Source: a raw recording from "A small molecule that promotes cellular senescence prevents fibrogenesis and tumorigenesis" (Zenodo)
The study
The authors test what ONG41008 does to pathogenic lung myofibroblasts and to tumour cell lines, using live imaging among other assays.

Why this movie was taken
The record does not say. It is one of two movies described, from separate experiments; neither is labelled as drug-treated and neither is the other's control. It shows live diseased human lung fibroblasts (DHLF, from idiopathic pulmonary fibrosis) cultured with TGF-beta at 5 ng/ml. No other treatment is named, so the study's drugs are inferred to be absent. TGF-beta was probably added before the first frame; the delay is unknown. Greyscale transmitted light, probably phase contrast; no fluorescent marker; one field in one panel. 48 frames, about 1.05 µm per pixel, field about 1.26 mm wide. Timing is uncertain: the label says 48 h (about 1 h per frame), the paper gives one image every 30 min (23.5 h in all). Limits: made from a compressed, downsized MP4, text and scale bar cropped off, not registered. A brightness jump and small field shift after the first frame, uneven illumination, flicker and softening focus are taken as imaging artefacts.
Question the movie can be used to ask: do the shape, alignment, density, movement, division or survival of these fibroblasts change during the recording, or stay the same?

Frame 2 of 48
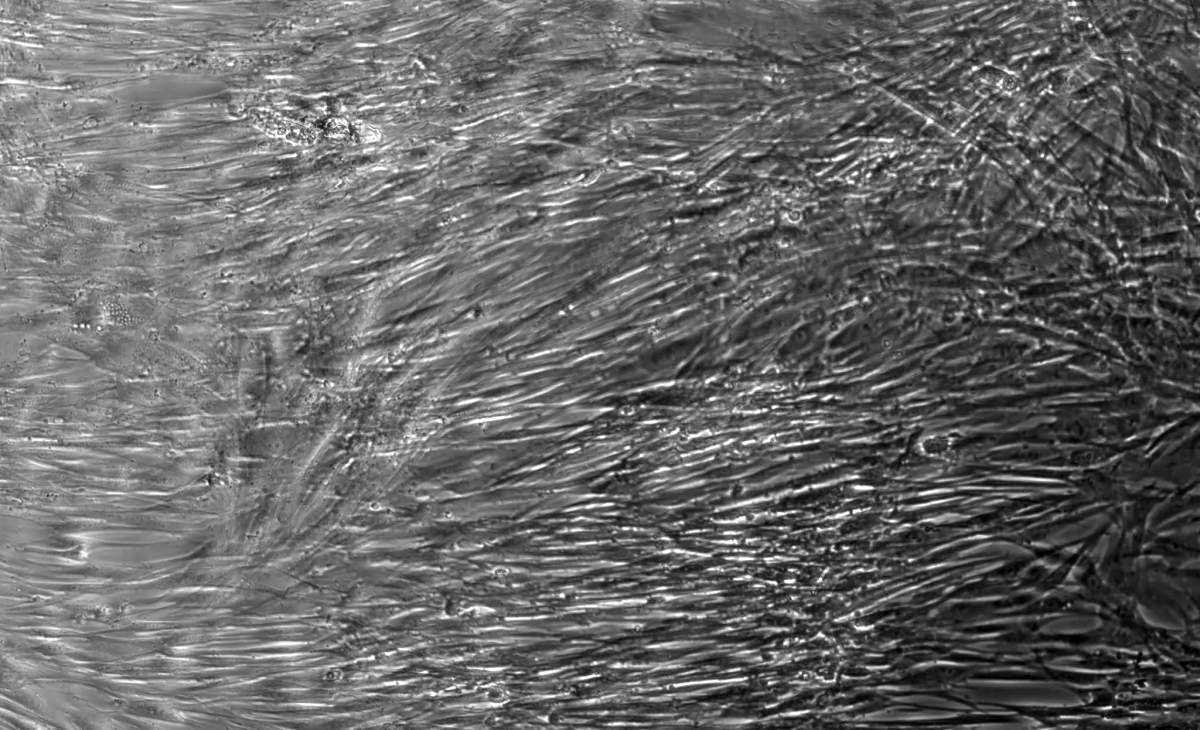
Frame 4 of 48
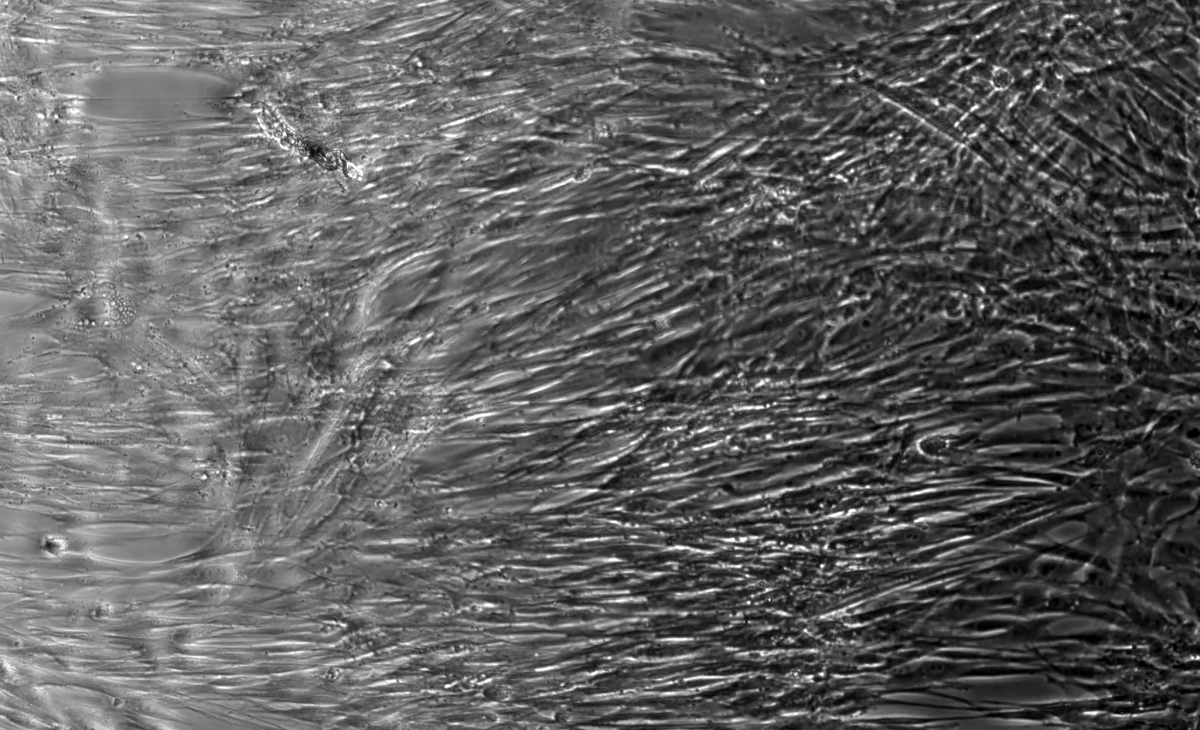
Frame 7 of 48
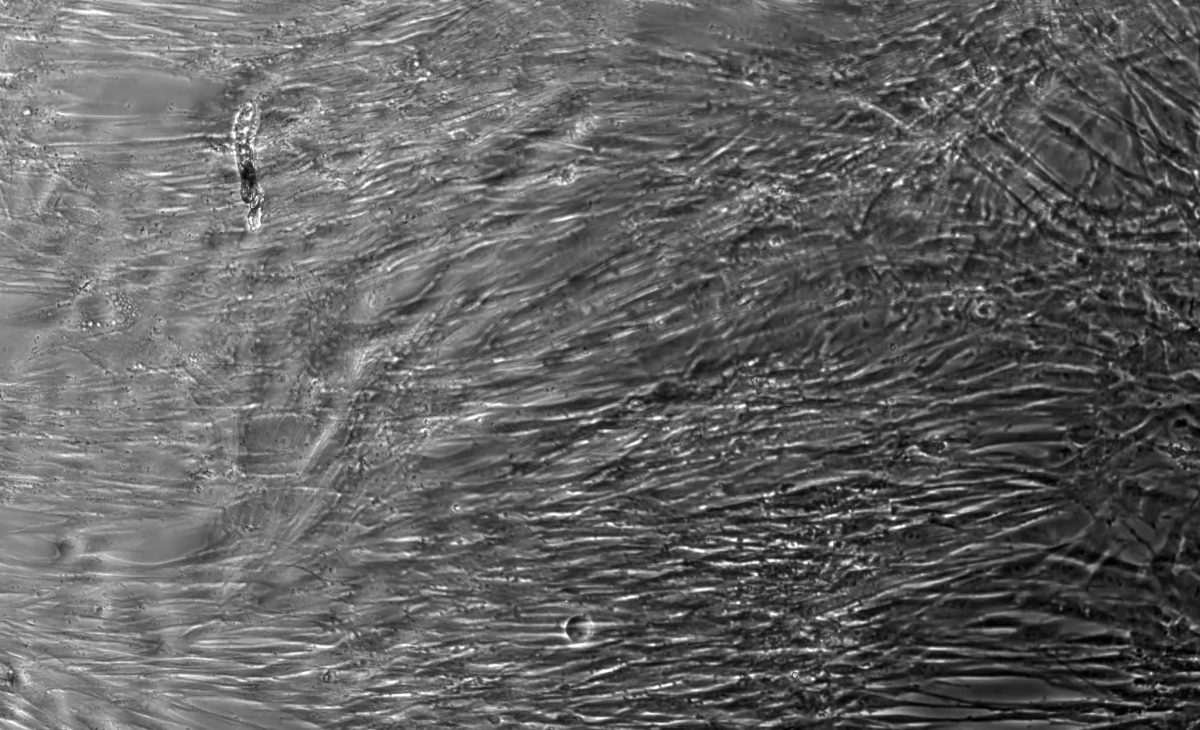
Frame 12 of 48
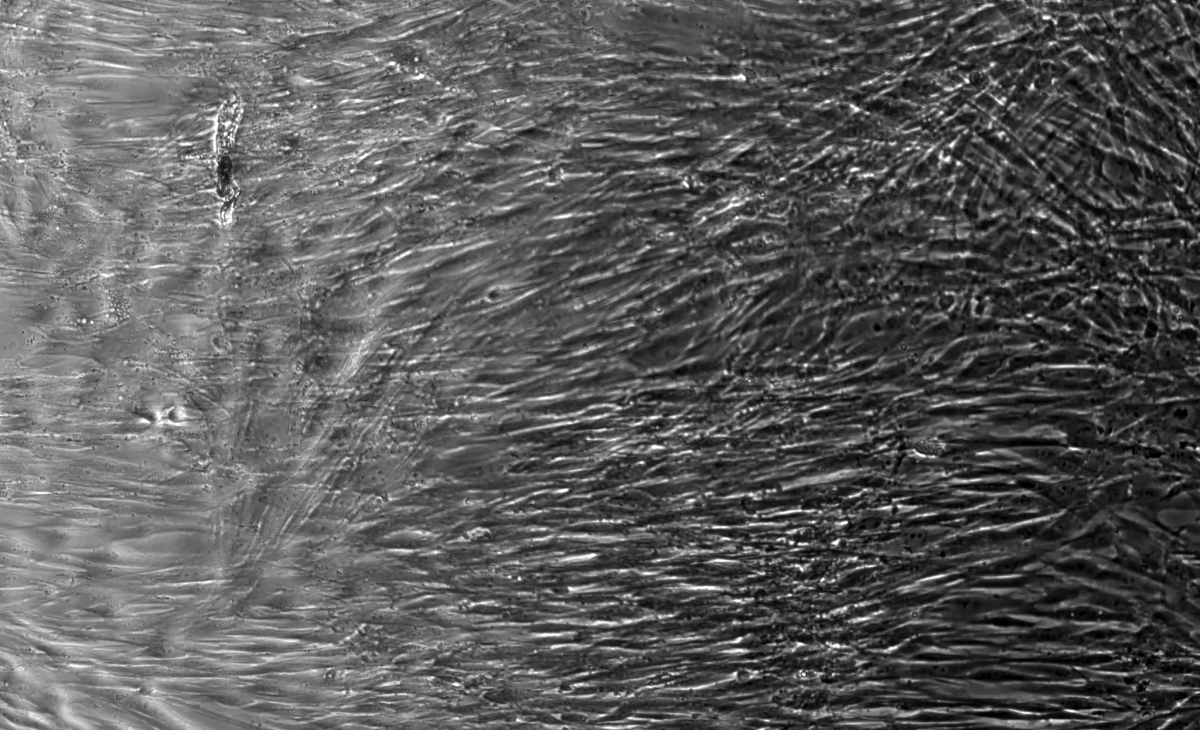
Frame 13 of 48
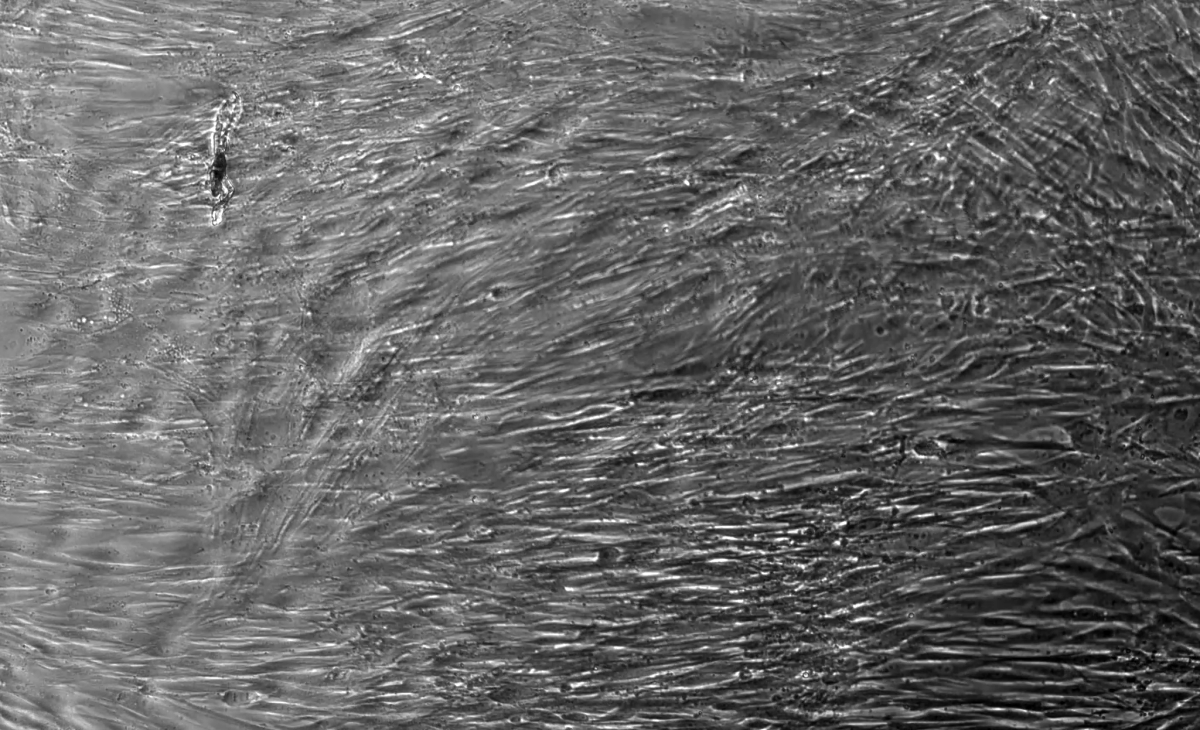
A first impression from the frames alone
Misaligned domains are lost while the sheet stays confluent and dividing, perhaps partly by overgrowth. Seen: two sets of strands cross at the upper right early on, and by frames 36-48 one set of arched oblique lanes dominates. The steep bundle fades under lane-parallel cells. The notes measured crossing-domain alignment rising from about 0.57 to 0.89 and then holding. Known: crowded spindle cells behave like an active nematic, but defects often jam at high density. Inference: ordering continues after local movement has fallen to about 0.85 µm per frame, so a slow process (turning, daughters respreading into the dominant lane, or a second layer growing over) may do it. Some cross-hatching is still faintly visible near the top of the domain in late frames, which favours overlay over complete turning.

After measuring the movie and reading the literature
Crossed fibroblast patches fade; how is unsettled
In one movie of a crowded sheet of scarred-lung fibroblasts, most patches pointing across the main direction faded from view; in one large patch they did not seem to swing round together, but whether they were covered, replaced or turned one by one cannot be told.

The decisive tests cannot be run: there is one movie, no focal stack, no labelled cells and no culture without TGF-beta. A census added on checking also went against the stronger form of the first reader's idea.

What is seen is a fading of minority orientations in an already ordered sheet. Of 62 tiles, 15 started with over 30% of their texture well off the late main direction, and it fell in 13 of 15. These tiles adjoin each other in one field. At the upper right, order climbs from about 0.65 at frame 6 to 0.91 by frame 33, but it had first fallen from about 0.8, so the first reader's gain starts near a trough. In the left bundle, steep texture drops from 27% to under 10% as lane-parallel texture about doubles.

Could the imaging have produced this? Blur does not reproduce the left bundle or the census mean, and sharpness-matched frames agree. At the upper right the second set follows focus, blur explains roughly a quarter to half of its fall, and about a third of the texture at the top is still crossed at the end. Real defocus of one layer differs from Gaussian blur, and the source is a softening, compressed MP4, so a contribution stays open.

How does a patch fade? In the one bundle tested, a synchronous turn would have swelled the intermediate angles to 0.15-0.29; they fall from 0.11 to 0.06. Cells turning a few at a time would escape this test. Fine steep stripes persist in part of that bundle at frame 48 and are real structure, which suggests something still lies across the lanes. Yet they peak about 100 px from the original bundle centre, are steeper, and renew within 4-8 frames. Across fading tiles, fine off-axis texture was kept in only 4 of 13, and its absolute power in none, in a movie where aligned tiles lose about half of theirs. Overlay is therefore a local possibility (about 0.35 for the left bundle), not a shown mechanism. Replacement and gap filling remain as likely, and some turning is likely at the upper right. Fine-scale defect counts fall with time but depend on window size, so defect loss is unsupported rather than excluded.

The source paper uses its fibroblast video for drug effects; the passages read do not discuss orientation or layering. The nearest paper opened, PMC10019763, shows crossed layers with z resolution in myoblasts and credits Elsdale's lung fibroblast work. What is left as new is only the setting and the fading. This is an ordinary behaviour of crowded spindle cells with an unresolved cause, and I score it low.

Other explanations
(1) Focal-plane drift alone: about 0.15 for the left bundle and about 0.35 as a substantial contributor at upper right. Blur and sharpness tests argue against it, but Gaussian blur does not mimic phase-contrast defocus of one layer, so it is not excluded. 
(2) Turning: synchronous turning of the left bundle about 0.05; asynchronous, cell by cell, about 0.2. At upper right some turning is likely: mean director moves from about 2 to 18 deg and the dominant band at the top from about 145 to 155 deg. 
(3) Departure, death or replacement by neighbours, gap filling: about 0.35; open gaps at upper right early. No cell was followed. 
(4) Defect annihilation: about 0.1; at 22 px windows 0 defects in most frames, 2-4 in f7-9 and f46-48 (f47's sit on debris; positions of f7-9 not listed); at 15 px 8-16 in early frames and 0-6 later, positions not checked, so not excluded at fine scale. 
(5) Fine striations as compression or diffraction artefact: about 0.2; correlated in time and scarce in the centre, but the source is a compressed MP4 and late frames are softer.

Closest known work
Nearest opened: PMC10019763, Crisscross multilayering of cell sheets (passages). Same: confluent spindle cells; crossed overlap at frontiers of oriented domains, layers keeping their orientations; also 'parallel bilayering' by dividing cells. It credits Elsdale and Foley 1969 with crisscross bilayering in human fetal lung fibroblasts. Differs: C2C12 mouse myoblasts, confocal z, stationary +1/2 defects; there crossed layers form, here a crossed orientation fades. Left as new: only the setting (IPF fibroblasts with TGF-beta, one field) and the fading; layering itself is not shown here. 
PMC2107743 and PMC2109350 (Elsdale): not in the open collection, known only through PMC10019763. 
PMC10878985, keloid fibroblasts (opened, passages): alignment in confluent scar fibroblasts with reduced overlap; exogenous TGF-beta1 did not induce actin alignment in normal dermal fibroblasts. Differs: dermal, labelled; overlap here is only inferred. 
PMC11459176 (not opened; abstract): model of nematic order from friction and motility.

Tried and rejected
General overlay across the sheet: came out against, 4 of 13 fading tiles keep fine off-axis share and 0 of 13 keep absolute fine power. My earlier statement that late striations overlie the old footprint (Spearman 0.82): withdrawn as non-specific; box-only value 0.27, peaks about 100 px apart. Synchronous turning of the left bundle: rejected by the synthetic turn, which replaces the insensitive centroid control of a check. Gaussian blur as the cause: rejected in the left bundle, kept as contributor at upper right. Static versus moving layer from texture persistence: both sets decay at similar rates. Defects: window-dependent, no conclusion at fine scale. Not re-measured: 0.85 um per frame, ordering after movement slows, division. Frame-to-frame texture correlation of the dominant upper-right sets rises from 0.68-0.70 to 0.87, consistent with slowing, with S near plateau by f30-33. TGF-beta effect: not testable, no control.

